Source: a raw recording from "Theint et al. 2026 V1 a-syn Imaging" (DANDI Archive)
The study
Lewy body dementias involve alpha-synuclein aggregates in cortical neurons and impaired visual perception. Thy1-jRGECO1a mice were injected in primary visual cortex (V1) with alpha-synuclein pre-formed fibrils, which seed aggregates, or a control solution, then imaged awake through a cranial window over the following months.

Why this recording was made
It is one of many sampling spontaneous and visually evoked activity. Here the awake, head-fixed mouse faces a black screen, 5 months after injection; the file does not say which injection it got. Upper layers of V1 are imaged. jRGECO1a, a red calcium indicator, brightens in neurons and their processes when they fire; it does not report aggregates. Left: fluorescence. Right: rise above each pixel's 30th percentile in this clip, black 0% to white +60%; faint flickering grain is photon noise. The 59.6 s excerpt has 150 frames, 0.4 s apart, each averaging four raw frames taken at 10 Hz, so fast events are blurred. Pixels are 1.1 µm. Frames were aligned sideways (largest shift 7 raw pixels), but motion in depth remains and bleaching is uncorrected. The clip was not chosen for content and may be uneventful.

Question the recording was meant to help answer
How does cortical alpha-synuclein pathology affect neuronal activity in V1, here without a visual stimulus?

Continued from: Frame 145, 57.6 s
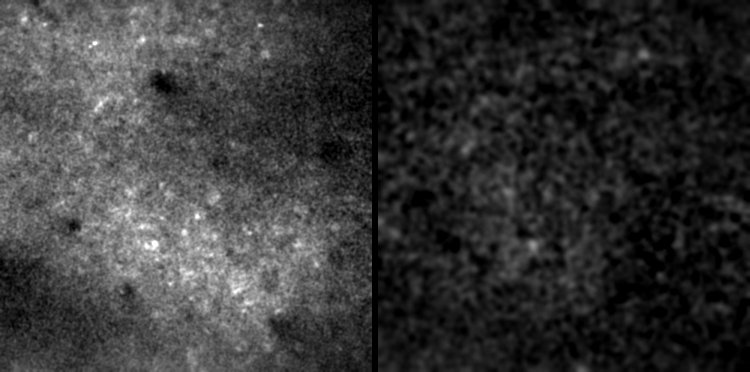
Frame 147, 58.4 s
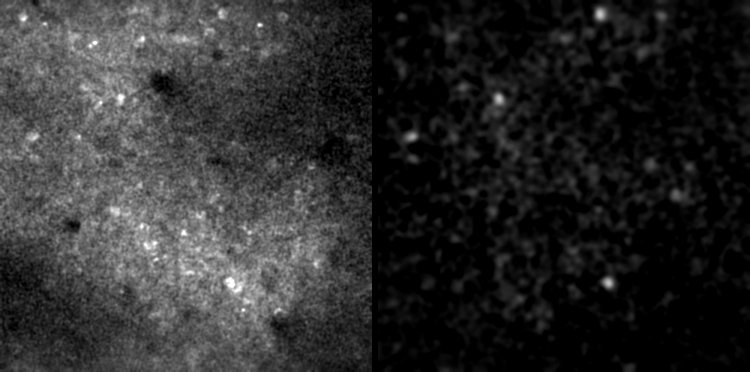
The shared rise falls away while a few structures brighten, so some cells or processes are probably firing as the common input ends. Neuropil drops from about 6% at 57.6 s to 2% at 58.4 s, first in the lower half by 58.0 s and then more widely. The fixed texture loosens slightly at 58.0 s and is near normal at 58.4 s, so the cortex may be starting to shift in depth, but too little to explain the fall.

One source near the top and one in the brighter neuropil appear at 58.0 s and hold through 58.4 s, as sustained firing would. A second top source, at a site active many times before, falls to about a third within 0.4 s, which calcium clearance allows. At 58.4 s a source beside the upper vessel, where clusters rose at 20.0 and 26.8 s, brightens next to a thin line, perhaps a dendrite, and another rises in the side neuropil. These are also sharp in the fluorescence, so with the tissue possibly moving, entry into focus remains an alternative.

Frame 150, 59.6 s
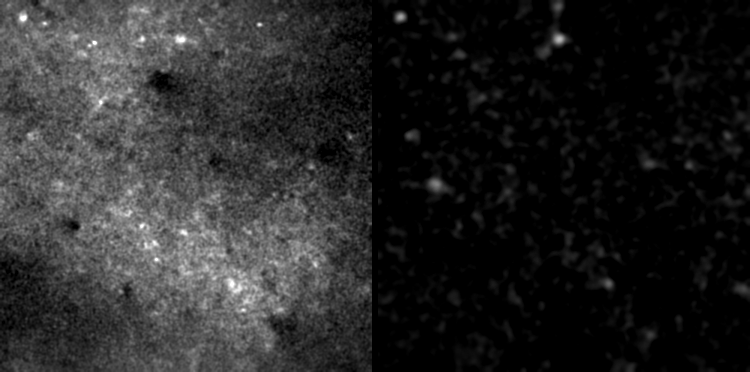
The cortex clearly shifts in depth again here, so the bright structures of this interval are weak evidence of firing. The fine texture departs from its usual pattern at 58.8 and 59.2 s, as it did around 8–10 s, and inactive puncta dim by up to a quarter. Several of the same spots light up in both episodes, including one at the upper corner and others in the dimmer and brighter neuropil. That is what a repeated move to the same depth would show, though cells recruited each time the mouse moves could also recur.

On the upper streak, a compact body brightens by 58.8 s, peaks at 59.2 s and is weaker but still raised at 59.6 s. Calcium entry and clearance would produce this, and the streak brightened at 13.2 s with little sign of displacement, but it also rose in the displaced frame at 10.4 s, so focus probably adds to it. Fainter signal beside it at 59.6 s could be connected dendrite.

The neuropil is mildly raised, about 5%, at 58.8–59.2 s, then falls to 1% within 0.4 s. Shared input or arousal with the movement may underlie the rise. The source beside the upper vessel drops out, returns at 59.2 s and vanishes again, and the brighter-neuropil source that held at 58.0–58.4 s has weakened.

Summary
In this patch of upper-layer V1, spikes let calcium into excitatory neurons and their processes, jRGECO1a brightens, and the signal then falls, halving in roughly 0.1–0.2 s in other Thy1-jRGECO1a mice [PMC6181368]. With only a black screen to see, recurrent, thalamic and arousal-related input probably drives firing. Two kinds of activity overlap. The neuropil rises and falls together by up to about 10%, often within 0.4 s: a long rise at 7.2–10.4 s, shorter ones at 20.0, 48.0–48.4 and 57.6 s, and near-silence at 18.8–19.2, 25.2 and 51.2 s. On top of this, compact cells or processes fire sparsely, usually for a second or less. A crescent-shaped cell was active at 0.0–0.4 and 6.0–6.8 s, a ringed soma and several other sources joined the neuropil at 20.0 s, and local groups took turns at 26.8–29.2 s. One site in the brighter neuropil fired about a dozen times, including 5.6, 17.2–18.0, 36.8, 39.2, 48.8–49.6 and 52.4–52.8 s. The cortex clearly shifted in depth only at about 7.6–10.4 and 58.8–59.2 s, probably with posture or movement; then compact sources cannot be trusted. At the other large neuropil swings the fixed texture stayed in register, so they are probably real shared activity.

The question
This movie does not answer how synuclein pathology affects V1 activity. The injection is unknown, jRGECO1a does not show aggregates, and there is no matched control. It does describe spontaneous activity in one field: sparse sources with a few repeat firers, brief shared neuropil rises, and no sustained network-wide hyperactivity or lasting silence. Another clip from this mouse at the same age, with almost no sideways motion, shows neuropil swings of similar size, as do clips from other mice, so these swings do not mark this recording as abnormal. In another model, striatal fibril injection raised spontaneous activity and synchrony in layer 2/3 of somatosensory cortex after nine months [PMC8643497]; a single minute cannot test that here. Averaging over 0.4 s also blurs event rates and fine timing. An answer needs many cells and mice, compared by injection.

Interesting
1. Neuropil and compact sources are partly coupled. Outside the displaced periods, about three times as many sources were raised in the brightest fifth of neuropil frames as in the dimmest fifth. Yet neuropil rose at 31.2 and 50.4 s with few sources, and the repeat-firing site stayed bright as neuropil collapsed at 49.2 s. Input below spike threshold, or axons active from elsewhere, could explain the first, and a private drive the second. Confidence is moderate. Volume imaging with a calcium-insensitive label, plus pupil and running records, would test it.

2. Thin processes are sometimes active in view. At 28.4 s a straight line about 40 µm long lit up beside a bright body, and a streak near the top brightened along one stretch at 13.2 and 19.2 s, the latter while the neuropil was silent. Local dendritic calcium entry is possible. Confidence is moderate that these are processes and low that the entry was local. Faster imaging of sparsely labelled, traced dendrites would test it.

3. Some puncta, such as the pair near the upper edge, stay bright with little matching rise. In other mice jRGECO1a puncta overlap the lysosome marker LAMP-1 [PMC4846379], and Thy1-jRGECO1a lines show such accumulation [PMC6181368], so they are probably stored indicator, expected even without pathology. Confidence is moderate. LAMP1 and phospho-synuclein staining of the same tissue would test whether pathology changes their number.

